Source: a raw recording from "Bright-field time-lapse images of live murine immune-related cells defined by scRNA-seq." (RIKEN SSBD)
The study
The depositors filmed single live mouse cells, then isolated each with an automated cell picker and profiled it by single-cell RNA sequencing, which gave its type. One set covers three cell lines (T cell, leukemia, hematopoietic progenitor), the other primary blood mononuclear cells.

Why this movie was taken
It is one of many recordings in a collection pairing label-free images with sequencing-defined cell types; it was not chosen for a particular event. It shows one cell typed as the hematopoietic progenitor line, from a mixture of the three lines (mixture inferred from the file name). Greyscale bright field, Nikon Ti2-E, 20x objective, one focal plane; brightness is optical contrast and depends on focus, not a reporter. 30 frames, 1 min apart, 0 to 29 min. The field is a 32 x 32 µm crop, enlarged 4x to 0.08 µm per pixel, so fine detail is limited. The crop appears re-centred on the cell in each frame (inferred), so travel across the dish cannot be read. Contrast is fixed; no frames were dropped or averaged. No treatment or control is recorded; medium, temperature and substrate are unknown.

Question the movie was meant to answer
No specific question is stated; what do the cell's outline, surface and internal texture look like over 29 min, and do they change?

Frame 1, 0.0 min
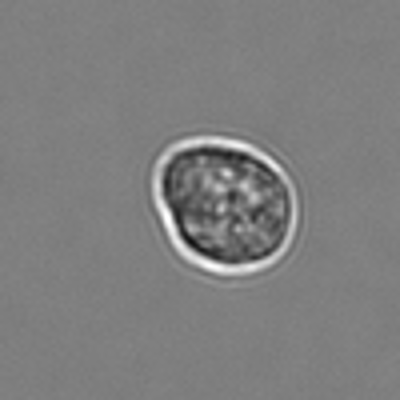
This haematopoietic progenitor is a blood-forming precursor grown as a line, a cell that normally lives loosely attached or in suspension and keeps dividing while staying uncommitted. In such cells, a thin actomyosin cortex under the plasma membrane pulls inward against cytoplasmic pressure and tends to round the cell. Local weakening of the cortex, or new actin polymerisation, lets the surface bulge or ruffle. A large nucleus usually fills most of the volume, leaving a narrow band of cytoplasm with mitochondria, vesicles and granules. The recording asks whether this outline and interior hold steady or remodel over half an hour, in a cell whose identity was later read from its RNA.

At the start the cell is about 11 µm across, compact and intact, with a smooth, continuous margin and no blebs, lamellipodium or uropod. It is not a perfect sphere: one flank is flattened and slightly indented, so cortical tension or adhesion is probably uneven there, although a single frame cannot tell a brief deformation from a lasting polarity. The interior is densely mottled, consistent with organelles and chromatin overlapping in projection, but no nuclear boundary can be traced. Nothing suggests division or death.

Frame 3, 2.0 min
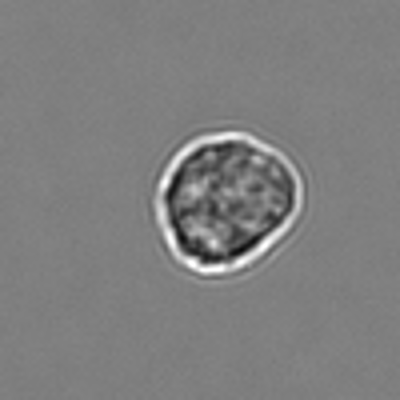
The progenitor is actively reshaping its surface within a minute or so, which means its cortex is being continually remodelled. At 1 min one side of the cell pushed out a broad, shallow protrusion about 5 µm wide and 1-2 µm deep, with a faint inner line across its base. By 2 min the protrusion is gone and that side has a continuous margin again. A bleb would fit: the membrane lifts off a weakened cortex under cytoplasmic pressure, then new actin and myosin pull it back, a cycle that takes a minute or two in other cells. The faint, textured look could equally be a thin actin-driven ruffle, and one frame cannot separate them.

The rest of the outline has become angular, and the flattened flank now lies on a different side. That argues against a fixed polarity, although the cell may have rolled. The interior mottling has also rearranged, by organelle movement, rotation or both. The cell's size is roughly unchanged.

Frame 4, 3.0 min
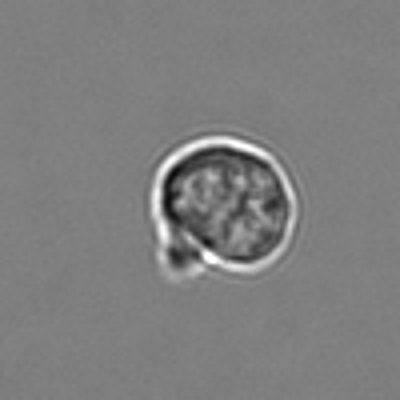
The progenitor has pushed out its surface again, so the protrusion at 1 min was not a one-off. In under a minute a lobe about 4 µm wide and 2-3 µm deep has grown from the previously closed, angular lower end of the cell. The body's margin continues as a sharp line across much of the lobe's base, but one side of the lobe runs smoothly into the cell outline, so it is probably an outgrowth rather than an attached fragment.

The base line and the lack of the body's coarse mottling fit a bleb: cytoplasm pushes membrane outward while the old cortex stays behind, and larger organelles are largely excluded. The lobe's soft, uneven edge still allows an actin-driven ruffle or a small foot-like protrusion.

The rest of the cell has become rounder, perhaps because its cortex contracted or the lobe relieved pressure. The mottling has rearranged again, and cell rotation remains possible. The body's size is nearly unchanged, which argues against gross swelling or shrinkage.

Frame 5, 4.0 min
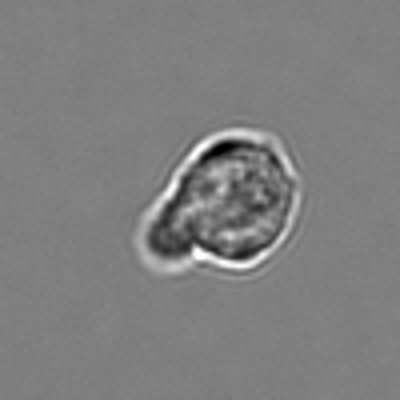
The progenitor has enlarged its lobe instead of pulling it back, so the cell is now briefly polarised into a round body and a blunt extension. The lobe has become smoother and rounder, reaching about 4 µm beyond the body, while the body looks narrower, as expected if cytoplasm has flowed into the lobe.

The line across its base has largely gone. Mottled cytoplasm now runs into the neck along one flank, while a sharp notch persists on the other. This strengthens the case for an outgrowth over an attached fragment. If it began as a bleb, the old cortex at its base has probably broken down, letting cytoplasm through; the rounded tip fits pressure-driven growth better than a thin ruffle. A change in tilt or focus could exaggerate the opening.

Most coarse mottling stays in the body, perhaps because the nucleus is too large to enter. The body's far side has become angular, so its cortex is also being reshaped. Whether this produces movement cannot be read here.

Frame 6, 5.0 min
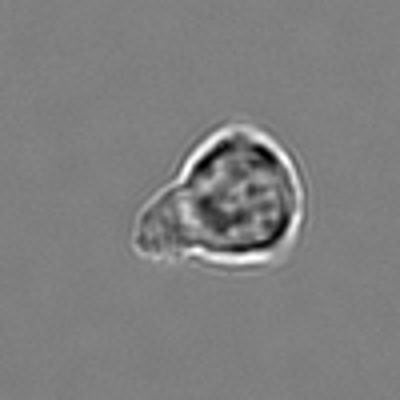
The progenitor still has a protrusion at the same site for a third frame, but its appearance has changed from a rounded, thick-looking lobe to a flatter wedge. It still reaches about 4 µm from the body, yet its base has broadened to about 5-6 µm, its rim contrast is much weaker, and fine streaks and a ragged lower edge have appeared. The ragged edge suggests that actin is now folding or extending the membrane, since a passive bleb would more likely stay smooth and round. The paler rim alone does not show thinning, because a lobe that moves into focus would also lose contrast.

A pale band like the body's margin crosses the base again. Either a cortex has been rebuilt there, or the lobe has shifted in height and the line's absence a minute ago was partly optical; this weakens the idea that the old basal cortex had broken down for good. Blebs in other cells inflate within tens of seconds (PMC9337749), so one lobe could also have been replaced by another between frames.

The coarse mottling remains in the body, so the nucleus and larger organelles have probably not entered. The body has drawn to a blunt point at its top and flattened below, showing that cortical remodelling is not confined to the lobe.

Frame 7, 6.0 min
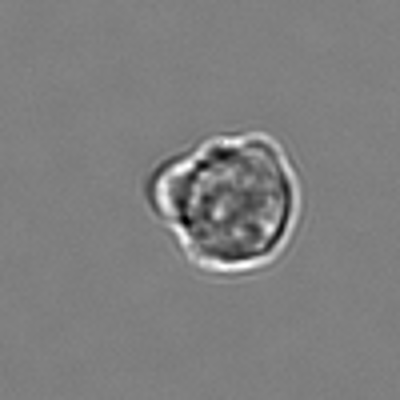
The progenitor has drawn in most of its wedge-shaped protrusion within a minute, leaving a compact cap that reaches only about 2-2.5 µm beyond the body. Actin disassembly and myosin contraction would return membrane and cytoplasm to the body this way, and the body has indeed become rounder and fuller below. The streaks and ragged edge are no longer visible, so the ruffle-like state was probably short-lived, although the cell's rim is weaker all round and the focus has therefore shifted too.

The cap sits slightly higher on the same flank. It is smooth, lacks coarse mottling and is separated from the body by a dark boundary, as in a bleb with cortex across its base. It could be the wedge's shortened remnant or a fresh bleb formed as the wedge collapsed. Its bright inside and dark outer fringe reverse the usual edge contrast, so it lies at a different height from the body's edge and its true length is uncertain.

The pointed top has been replaced by a shallow dent beside a small, low bulge, so the cortex is probably yielding at more than one site. Repeated activity on one flank hints at local weakness or brief polarity, though rotation prevents a firm conclusion.

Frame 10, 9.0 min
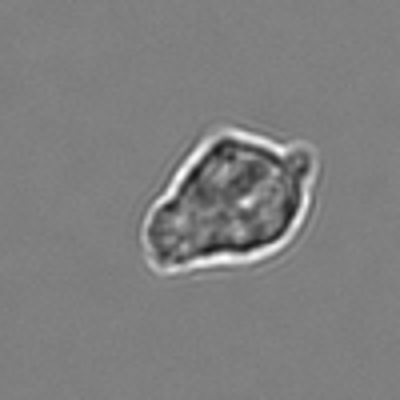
The progenitor has turned a narrow-based protrusion into a broad extension of its body, elongating to about 14 µm, or nearly 16 µm with a new knob at the other end. At 7 min the body was almost round, with a smooth lobe about 3 µm long on the previously active flank and the body's margin still crossing its base. By 8 min that line was gone and the body tapered into the lobe. By 9 min the neck has widened and coarse mottling fills the lobe, so cytoplasm and probably organelles have moved in, unlike at 4 min.

The loss of the basal line fits a bleb whose old cortex dissolves, though actin growth could help widen it. At this flank the line has already vanished and returned once, so a change in the lobe's height may account for part of it. The filling of the lobe by 9 min is stronger evidence that the base really opened. Contraction of the body could drive the flow, but the body is no narrower than at 7 min, so the frames do not show it.

The new knob, about 2 µm wide, has appeared where the margin looked flat and faint at 8 min. It may be a second bleb or an early uropod-like tail. The persistent active flank suggests short-term polarity, but migration cannot be judged.

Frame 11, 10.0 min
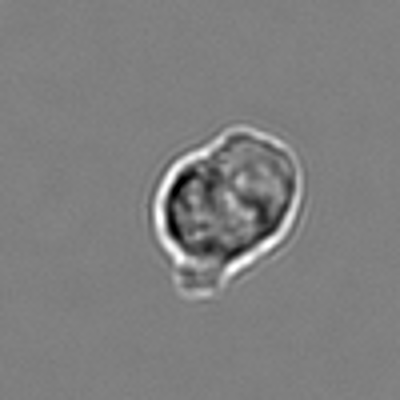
The progenitor has redistributed its elongated body within a minute rather than simply rounding up. The broad extension at the old active flank has drawn back, so it was not a lasting front, while the opposite end, which carried the small knob, has swollen into a broad, pale bulge with a thin rim and a shoulder on one flank. The whole cell is only slightly shorter, about 14 µm including a new stub, with a body of roughly 10 by 12-13 µm. Myosin contraction of a cortex rebuilt around the old extension would push its mottled contents toward a weaker site in this way, though rotation or tilt could contribute.

The knob probably widened and filled as cytoplasm arrived, which fits a bleb and weakens the uropod reading. A dark internal arc beside the bulge could be residual cortex marking the former edge, a fold or the nuclear edge.

The blunt stub, about 4 µm wide and 2-3 µm long, stands at the lower end. The body's margin crosses its base and coarse mottling is largely absent, as in the earlier bleb-like stages. Its squared tip and faint texture still allow an actin-driven ruffle, and it could be the old extension's remnant.

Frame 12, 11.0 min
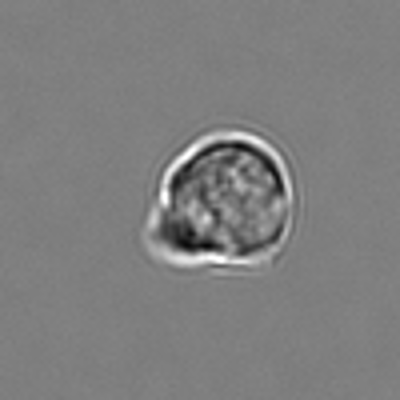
The progenitor has rounded up over this minute, withdrawing its bulges at opposite ends and leaving one low, broad corner on its lower flank. The shoulder and pale bulge have given way to a smooth dome with an evenly strong rim, as expected if cortex reassembled under that membrane and myosin tightened it. The dark internal arc has gone too, so it was more likely residual cortex or a fold than a lasting nuclear edge, though rotation could hide it.

The squared protrusion no longer stands out. Beside its former site, the corner is about 5 µm wide but reaches only 1-1.5 µm beyond the body, with no line across its base and dark contents continuous with the cytoplasm. It is probably that protrusion, shortened and merging with the body; a new bulge or a change in tilt would look similar. Its blurred rim suggests a different height. A faint second line under the adjacent margin could be a thin membrane fold or only diffraction.

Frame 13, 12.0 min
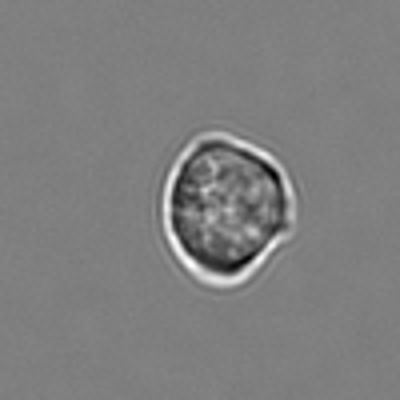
The progenitor has absorbed the last of its broad corner and now holds a compact, slightly elongated body, about 10 by 12 µm. The flank that carried the corner is smoothly curved with an even rim, and the dark contents behind it have dispersed into general mottling. This supports reading the corner as a protrusion being withdrawn, probably by myosin pulling on a rebuilt cortex. The faint second line beneath the margin has also gone, so any fold there was brief.

The cell has not settled into a sphere. Its upper and lower ends are bluntly tapered and two stretches of margin are nearly straight, so cortical tension is probably still uneven. On the side opposite the former corner, a small point reaches about 1 µm or less beyond the body, with a weaker rim just above it. It could be a starting bleb, a small ruffle or a remnant carried round by rotation, which the rearranged interior also allows.

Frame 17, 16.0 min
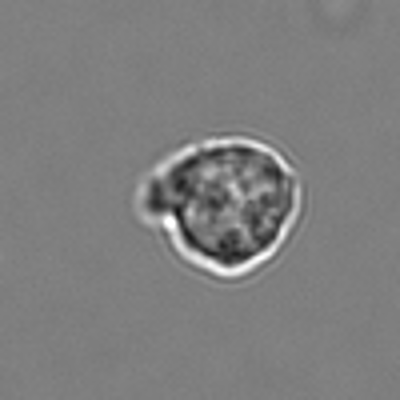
The progenitor has gone through a brief quiet phase and then restarted its protrusion cycle. At 13 min it was nearly round, apart from a faint, uneven swelling about 1 µm high, more like a small ruffle or low bleb than a lobe. By 14 min that too was gone and the margin was closed, so the cortex had probably regained fairly even tension.

That state did not last. At 15 min the cell became angular and pushed out a low bulge about 4 µm wide, with the body's margin still largely crossing its base. By 16 min the bulge reaches about 2.5 µm, and dark cytoplasm joins it to the body along one flank, while a sharp notch remains on the other. This repeats the sequence at 3-4 min and supports a bleb whose basal cortex breaks down, although actin growth may assist.

At the opposite end, a shallow bulge with a thin rim and an inner line suggests a second weak site. The shifting mottling still allows rotation, so a fixed front cannot be assigned.

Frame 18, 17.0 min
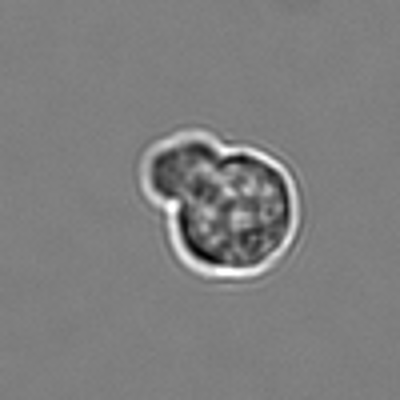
The progenitor has inflated its low bulge into a large, smooth lobe within a minute, now about 6 µm wide and reaching roughly 4 µm beyond the body. The notch seen at 16 min persists on one flank, while the lobe has spread along the other and ends at a new notch. The membrane has therefore probably peeled from the cortex sideways as well as outward, with intact cortex holding the edges of the neck.

No line crosses the base, and coarse mottling extends through the neck while the tip stays more uniform. Cytoplasm has probably flowed in, with larger organelles lagging behind. The smooth, evenly rimmed dome strengthens the bleb reading over a ruffle. Its rapid growth from a small bulge argues against a division furrow.

The body has become rounder, losing its lower point, and the shallow bulge opposite has gone. Contraction there may have helped fill the lobe, although rotation could also hide that bulge.

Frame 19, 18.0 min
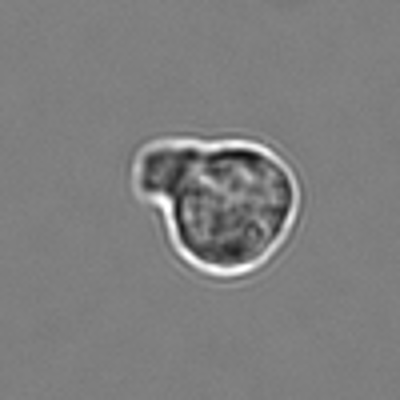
The progenitor has reshaped its lobe without yet shortening it, while the cortex around the lobe is probably being rebuilt. The smooth dome has become a narrower, blunt-cornered stub about 5 µm wide, but it reaches about as far beyond the body as a minute ago and the whole cell is still about 13 µm long. Its upper notch has almost flattened into a continuous margin, whereas the lower one persists. The membrane is therefore merging with the body mainly along one side, so the neck is being remodelled before the tip is withdrawn.

A dark band now crosses much of the neck, where mottled contents were continuous at 17 min. It could be cortex re-forming at the base, a fold as the neck tightens, or dense cytoplasm; tilt could also produce it. The squared tip fits uneven contraction or new actin under the bleb membrane, so a ruffle-like contribution remains possible.

The body's mottling has become finer and less contrasted, through organelle rearrangement, rotation or a focus change. A small ring low in the body is probably a vesicle.

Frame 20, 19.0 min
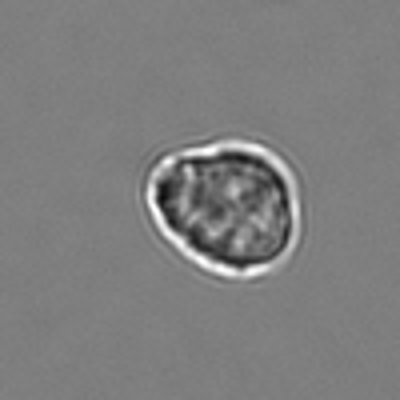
The progenitor has taken its stub back into the body within a minute, ending a lobe that still stood at full length a minute ago. The cell is now a single tapered shape, about 10.5 by 12.5 µm. The tip has drawn back by roughly 1 µm, and the sharp lower notch has become a nearly straight flank. The lobe was therefore not simply pulled in: its neck also widened until lobe and body merged, probably as cortex rebuilt under the lobe contracted and cytoplasm redistributed. Tilt could exaggerate the change.

The blunt end and a shallow dip in the upper margin mark where the lobe stood, so tension has probably not evened out. The dark band across the neck is gone, making a lasting new basal cortex less likely. A pale streak now lies near there, perhaps a fold or an organelle boundary. The small ring is no longer recognisable, and the mottling is coarser, through organelle movement, rotation or focus.

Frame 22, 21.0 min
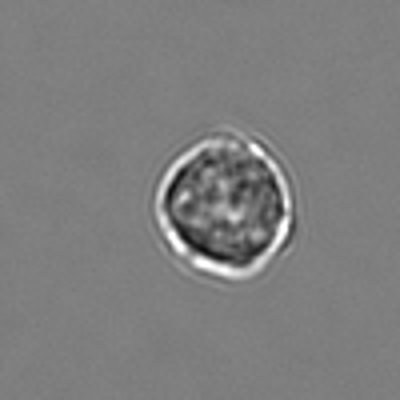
The progenitor has finished absorbing its lobe and returned to a compact, nearly round state, about 11 µm across, for the second time after a large protrusion. By 20 min the blunt end where the lobe stood had become a broad curve and the dip beside it had gone, consistent with rebuilt cortex evening out tension there. The lower corner on the opposite side stuck out with a weaker rim at 20 min, but has blended into the outline by 21 min, leaving only a blunt lower point.

The surface is not fully quiet. At the top, a faint bump at 20 min has become a low, pale cap, less than about 1 µm high, where the strong rim is interrupted. This could be a small bleb starting or a thin ruffle, although a local focus difference would also weaken the rim.

Dark curved bands inside the cell at 20 min have given way to fine mottling. They ran parallel to the margin while the cell's edge was unusually dark and broad, so they were probably a passing focus effect rather than folds or a nuclear edge.

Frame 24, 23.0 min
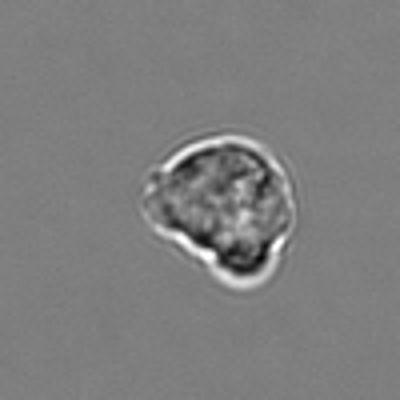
The progenitor has ended its second quiet phase and is protruding at more than one site again. At 22 min the low cap at its top had become a pointed, textured peak about 4 µm wide and 1.5-2 µm high. The pointed shape fits an actin-driven ruffle better than a pressure-inflated bleb. The lower margin looked uneven then too, but the whole rim was weak and the peak was bright with a dark fringe, so some of this texture reflects a different height or focus.

By 23 min the peak is gone and a smooth rim covers that end, while a rounded lobe about 5 µm wide and 2-2.5 µm long has grown from the blunt lower point. Notches flank its neck and no line crosses its base, so cytoplasm probably entered within this minute. The smooth dome favours a bleb. A second bulge, about 2 µm high with a thin rim and a small granular fold at its edge, could be a ruffle, a weak bleb or the former peak carried round by rotation. Such differing shapes suggest that the cell uses both pressure and actin growth.

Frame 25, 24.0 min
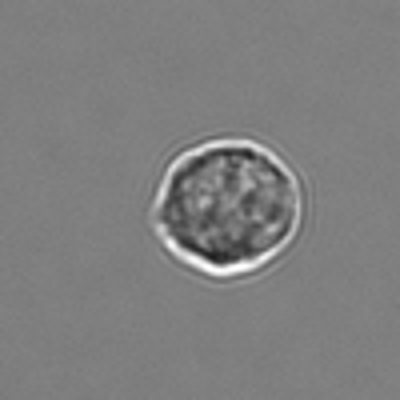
The progenitor has pulled in both protrusions within one minute and rounded up for the third time, to about 11 by 12 µm. The lower lobe has shrunk to a blunt corner over dark cytoplasm, its neck notches are gone, and the flanks beside it have filled outward. The body has therefore deepened as the lobe vanished, as expected if myosin contracted a rebuilt cortex and returned the lobe's contents. The larger lobe of 17 min took at least two minutes to merge, so recovery time varies, perhaps with lobe size or how quickly actin reassembles.

The second bulge has collapsed to a faint point under 1 µm high, where the strong rim is still interrupted. It may be residual ruffle membrane or a site still weakly supported. Rotation could hide one protrusion, but losing both while the body fills out favours real retraction. The repeated return to a similar size suggests reversible remodelling rather than progressive damage.

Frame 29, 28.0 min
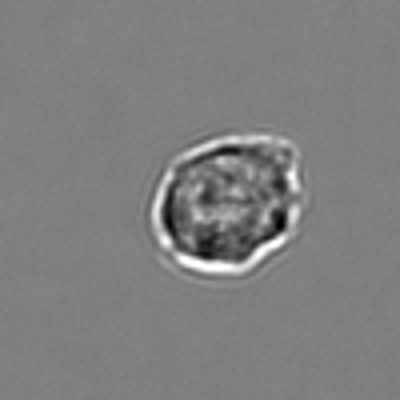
The progenitor has built a tapered end over two to three minutes and then blunted it without rounding up, so its third rounded phase lasted only about a minute. At 25 min a pale cap under 1 µm high broke the otherwise even rim. By 26 min dark cytoplasm lay beneath it and the body had become a teardrop. By 27 min the cell was about 13 µm long, its flanks straightening toward a narrow, weakly rimmed tip. The cap probably began as a small bleb or ruffle. The gradual taper without a neck then suggests that actin growth at the tip, or contraction of the flanks, drew the body after it, unlike the ballooning lobe of 17 min.

By 28 min the cell is still about 13 µm long, but its narrow tip has given way to a blunt, textured corner and its long axis points another way. The corner may be the former tip carried round by rotation, or a new ruffle; either way the elongation itself has not yet been undone. Nearby, the rim is interrupted and the margin dips inward, consistent with uneven cortical tension at several sites.

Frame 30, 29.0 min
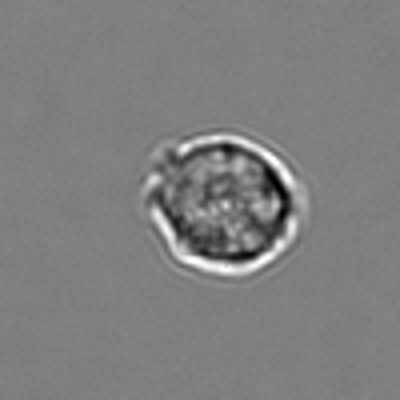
The progenitor ends the recording rounding up again while two patches of its surface stay active. The textured corner has merged into a smooth arc and the indented flank has filled out, leaving a body about 11-12 µm across, as expected if rebuilt cortex contracted and cytoplasm was redistributed.

On the side opposite the former corner, the strong rim breaks up over about 5 µm into a ragged, granular fringe about 1 µm high. This fits a small actin ruffle better than a smooth bleb, although the old corner carried round by rotation is possible. Where the rim was interrupted at 28 min there is now a pale cap under 1 µm high, with dark margin continuous beneath it, consistent with a small bleb lifting off the cortex.

Over 29 min the cell has repeatedly protruded and recovered near its starting size, with no visible division or lasting front. This suggests a living, reversibly remodelled cortex, but its molecular drivers and any migration remain unresolved.

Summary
This haematopoietic progenitor probably balances cytoplasmic pressure against an actomyosin cortex. Where the cortex weakens, the membrane can bulge. Actin growth can also push it out, and a rebuilt, contracting cortex can return the contents to the body.

The cell began compact, about 11 µm across, with one flattened flank. A shallow protrusion came and went at 1-2 min. A lobe grew at 3-4 min, looked like a streaked wedge at 5 min and was reduced to a cap by 6 min. The cell elongated to nearly 16 µm, including a small knob, at 9 min; its contents then shifted toward the opposite end at 10 min, and it was compact at 12 min. After near-rounding at 13-14 min, a smooth lobe was fully extended at 17-18 min and merged back by 19-21 min. Further protrusions appeared at 22-23 min, and a second elongation, to about 13 µm, at 26-28 min. At 29 min the body was again near its starting size, with a ragged fringe and a small pale cap. Projected area rose with elongation but not with time, which argues against swelling. Molecular drivers were not imaged.

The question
The movie answers the descriptive question clearly for outline and surface, but only partly for internal texture. The outline changes repeatedly and reversibly: compact at 0, 12 and 21 min, capped and dented at 6 min, elongated at 9 min and strongly lobed at 17 min. The surface alternates between a smooth, continuous margin and rounded lobes, low caps or ragged fringes, the last still present at 29 min. The interior stays densely mottled and its pattern is largely rearranged from one minute to the next, but organelle movement, rotation and focus cannot be separated, and no nuclear boundary can be traced. No division or lasting front appeared. Blebs in other cells inflate within tens of seconds (PMC9337749), so one frame per minute may miss protrusions or merge successive ones. This behaviour may not typify the line: of two other progenitors recorded in the same collection, one was lobed in most frames and one stayed nearly round.

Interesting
1. The line across a lobe's base disappears as mottled cytoplasm enters (3-4, 7-9 and 16-17 min). The old cortex may dissolve, turning a bleb into part of the body. Low to moderate confidence: a pale band returns at 5 min and a dark one at 18 min, and lobes change height, so tilt could mimic it. The filled lobe at 9 min is the best case. Image F-actin and a membrane marker together in 3D, every few seconds.

2. Smooth lobes and textured, pointed or ragged protrusions occur in the same cell (17 versus 5, 22 and 29 min). It may use both pressure and actin growth, or a bleb may acquire actin. Low confidence, because focus also shifts, notably at 22 min. Inhibit Arp2/3 and myosin II separately, and score each type; partial Arp2/3 loss itself triggers blebbing in T cells (PMC7028084), so the balance may tip rather than one type simply vanish.

3. Large protrusions alternate with brief rounded phases (13-14, 21 and 24-25 min) without a lasting front. Contractility may fluctuate in a cell without stable polarity. The alternation is well supported; the cause is speculative. Film many cells for longer with myosin and RhoA reporters and a rotation marker, then add a chemoattractant or adhesive substrate.

